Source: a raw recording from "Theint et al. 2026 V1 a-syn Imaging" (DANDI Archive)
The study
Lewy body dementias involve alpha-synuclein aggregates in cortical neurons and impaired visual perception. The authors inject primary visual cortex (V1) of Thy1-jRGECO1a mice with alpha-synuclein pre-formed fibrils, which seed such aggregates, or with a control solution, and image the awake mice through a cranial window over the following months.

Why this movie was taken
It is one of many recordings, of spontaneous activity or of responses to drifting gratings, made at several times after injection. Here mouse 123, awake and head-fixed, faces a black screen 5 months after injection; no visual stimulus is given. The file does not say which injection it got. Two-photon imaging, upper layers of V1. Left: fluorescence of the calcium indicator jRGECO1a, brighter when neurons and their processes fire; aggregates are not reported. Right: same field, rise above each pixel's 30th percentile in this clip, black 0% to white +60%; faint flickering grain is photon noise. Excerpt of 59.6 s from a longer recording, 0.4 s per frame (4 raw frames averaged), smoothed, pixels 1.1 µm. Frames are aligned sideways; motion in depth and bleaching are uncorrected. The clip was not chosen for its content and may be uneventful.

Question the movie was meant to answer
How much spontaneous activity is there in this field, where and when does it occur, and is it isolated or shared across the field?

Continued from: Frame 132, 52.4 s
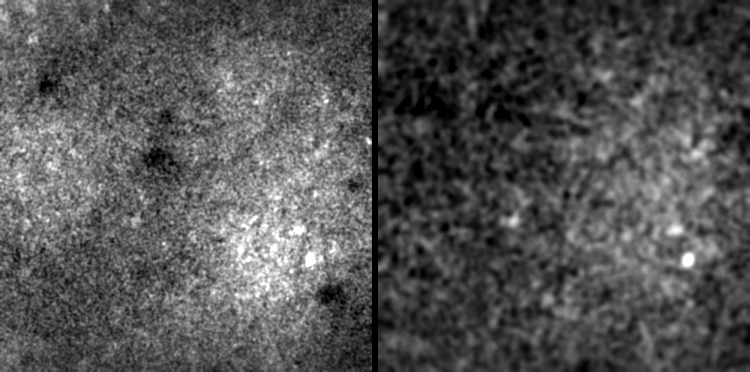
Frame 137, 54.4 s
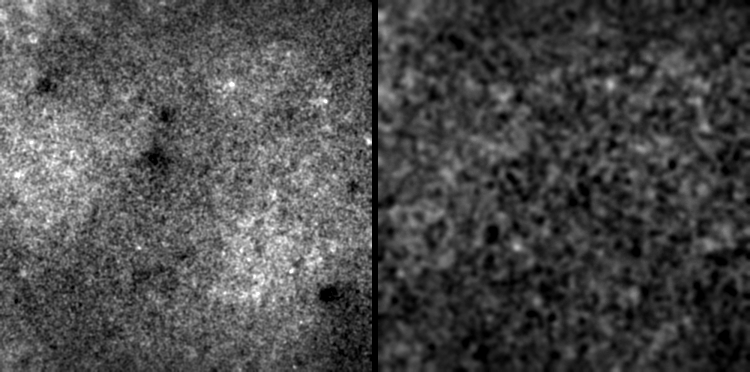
The network loses its shared activity almost completely, then recovers as firing moves to pyramidal cells on the other side of the field. Both strong sources of 52.4 s are much reduced by 52.8 s, when another about 130 µm away flares beside a patch of raised neuropil, at the site that opened the first burst at 0.4 s; the wider signal is only partly down. By 53.2 s that source is gone and almost all tissue is at or below baseline. So fast a collapse fits synchronous activity ending, given this indicator's short decay, and the fixed bright points persist.

At 53.6 s the repeatedly active cell of 44.0 and 48.8 s rises in weakly recovering neuropil; at 54.0 s a different one on the same side flares strongly, with weaker ones across the field, and it is gone by 54.4 s. Brief, separate spike bursts explain this best. The neuropil is then moderately and rather evenly raised without a dominant soma.

At 52.8 s a ring remains where the strongest source had been nearly solid. This is the cell's indicator-filled cytoplasm around its nucleus seen again as calcium falls; a change of focus is not needed to explain it.

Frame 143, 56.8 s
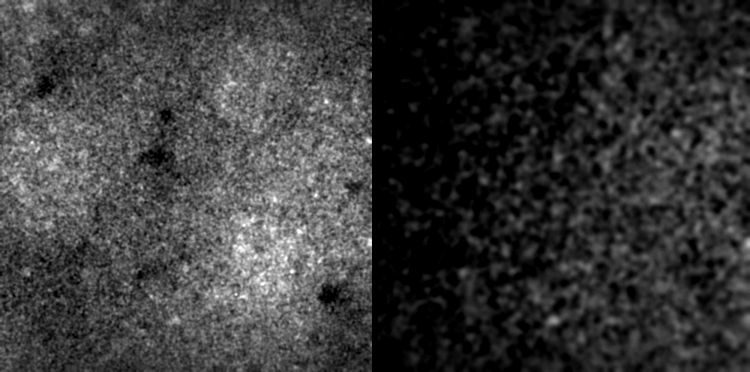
The network loses its shared signal again and then stays mostly quiet, with little strong firing by its pyramidal cells. Neuropil calcium remains raised at 54.8 s, when a small group of compact sources rises modestly on one side, perhaps sharing local input. By 55.2 s these sources are gone and nearly all tissue is at or below baseline. Weak neuropil signal returns at 55.6 s with a few scattered sources, which are lost by 56.0 s, as expected for sparse, brief firing. No clear source follows through 56.4 s.

At 56.8 s the neuropil recovers on the side where the group had risen, to about 10% above baseline, and stays at baseline on the other. Regionally clustered synaptic input could do this, as at 0.4 s, when one side also rose alone. A tilt of the tissue could mimic it, but the vessel gaps change no more than noise, so the asymmetry is moderate evidence of regional activation.

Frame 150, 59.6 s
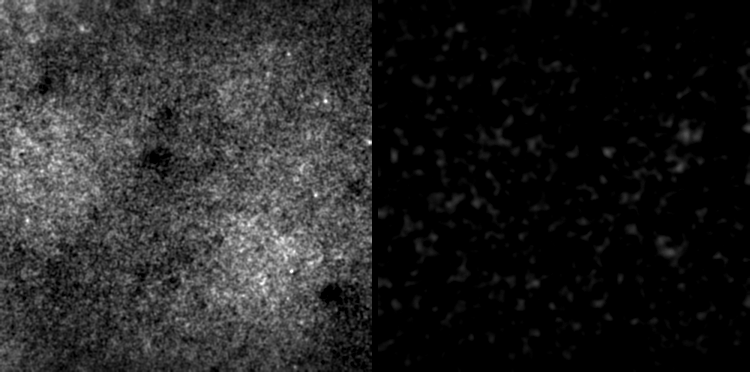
The network ends the clip with one more shared episode, then falls quiet as its last pyramidal cells stop firing. Neuropil calcium spreads to the formerly quiet side by 57.2 s, reaching about 16% above baseline, when a source beside the central vessel gap, active before at 50.8 s, and another near the field's margin flare. The first persists at 57.6 s while the second fades to a trace and a new, strong source appears at the opposite edge. By 58.4 s all three are gone and the neuropil is low, yet another compact source fires strongly: the cell that had fired at 28.8, 44.0, 48.8 and 53.6 s. Its weak remnant at 58.8 s fits calcium clearance after a spike burst. A weaker source at 58.4 s lies on tissue already bright and is less certain. Almost everything is at baseline by 59.6 s.

The vessel gaps do not change beyond noise across the shared rise, so it is probably calcium in many axons and dendrites. Across the minute, strong firing is sparse, brief and widely distributed, and some cells fire again and again. The neuropil signal is largely shared. Overall brightness falls only about 2% over the clip, so bleaching adds little to this final low.

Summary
Pyramidal neurons in upper V1 carry jRGECO1a. Spikes admit calcium, which brightens the cell body and, across many axons and dendrites, the neuropil. With only a black screen in view, recurrent, thalamic and arousal-linked input probably drives this firing.

The network alternated between lulls and brief, shared activity. A field-wide episode with several strong sources peaked at 0.8 s (about 14% above baseline). Cells then mostly fired singly or in small groups (2.4, 10.0, 12.0 and 14.8 s), each usually for one to three frames. The largest episode came at 34.8 to 35.2 s (26%, then 18%); others included 30.8 to 32.0 s, 42.8 to 43.2 s, 52.4 s and 57.2 s, with different cells peaking at different moments. Between these the tissue fell well below its usual level, most at 51.6, 22.0 and 39.6 s. Neuropil often rose or fell within one frame, which the indicator's half-decay of under 0.2 s in Thy1 mice allows [PMC6181368]. The two largest vessel gaps swung less than half as much as the tissue around them, most fixed bright points did not swing with it, and fine structure nearly matched between bright and dim frames. Changing laser power or depth motion is therefore an unlikely main cause.

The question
The movie answers most of it. Strong firing is sparse and brief: by a strict count, about a third of frames have no compact source, the mean is about one, and the maximum is five (0.8, 30.8 and 54.0 s). Sources occur throughout the field and the minute. Isolated firing is clear at 12.0, 14.8 and 51.2 s; at 50.8 s three distant sources flare without raised neuropil. Some cells recur: one fires in five separate episodes (28.8 to 29.6, 43.2 to 44.0, 48.8, 53.6 and 58.4 s). The neuropil signal is largely shared: regions across about 400 µm rise and fall together (mean correlation 0.89), with occasional one-sided rises (0.4, 56.8 s). Sources are more frequent when neuropil is bright, though the link is loose. Small depth shifts cannot be fully excluded without a reference channel. Nothing here shows an effect of alpha-synuclein.

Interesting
First, somatic firing and neuropil signal partly uncouple: cells flare in quiet neuropil (50.8, 51.2 s), and neuropil rises without strong somata (3.2, 18.4, 22.8 s). This could mean that local spiking and incoming input vary separately; V1 neuropil is known to be more coherent than cell firing [PMC5519560]. I am fairly confident of both observations, less of their cause. Axon-targeted indicators and volumetric imaging would test it.

Second, field-wide brightening recurs irregularly, with little memory beyond one or two frames. Arousal or locomotion could drive it. Confidence that it is mainly neural is moderate to high; confidence in arousal as the cause is low. Pupil, running and calcium-independent reference recordings would decide.

Third, strong firing sometimes passes between neighbours (35.2 to 36.8 s) or recurs in one cell (43.6 to 46.0 s). Recurrence is clear, but locally connected subnetworks or chance could both explain the passing. Longer recordings with segmented cells, compared with time-shuffled traces, would show whether sequences repeat; targeted optogenetic stimulation would test coupling.

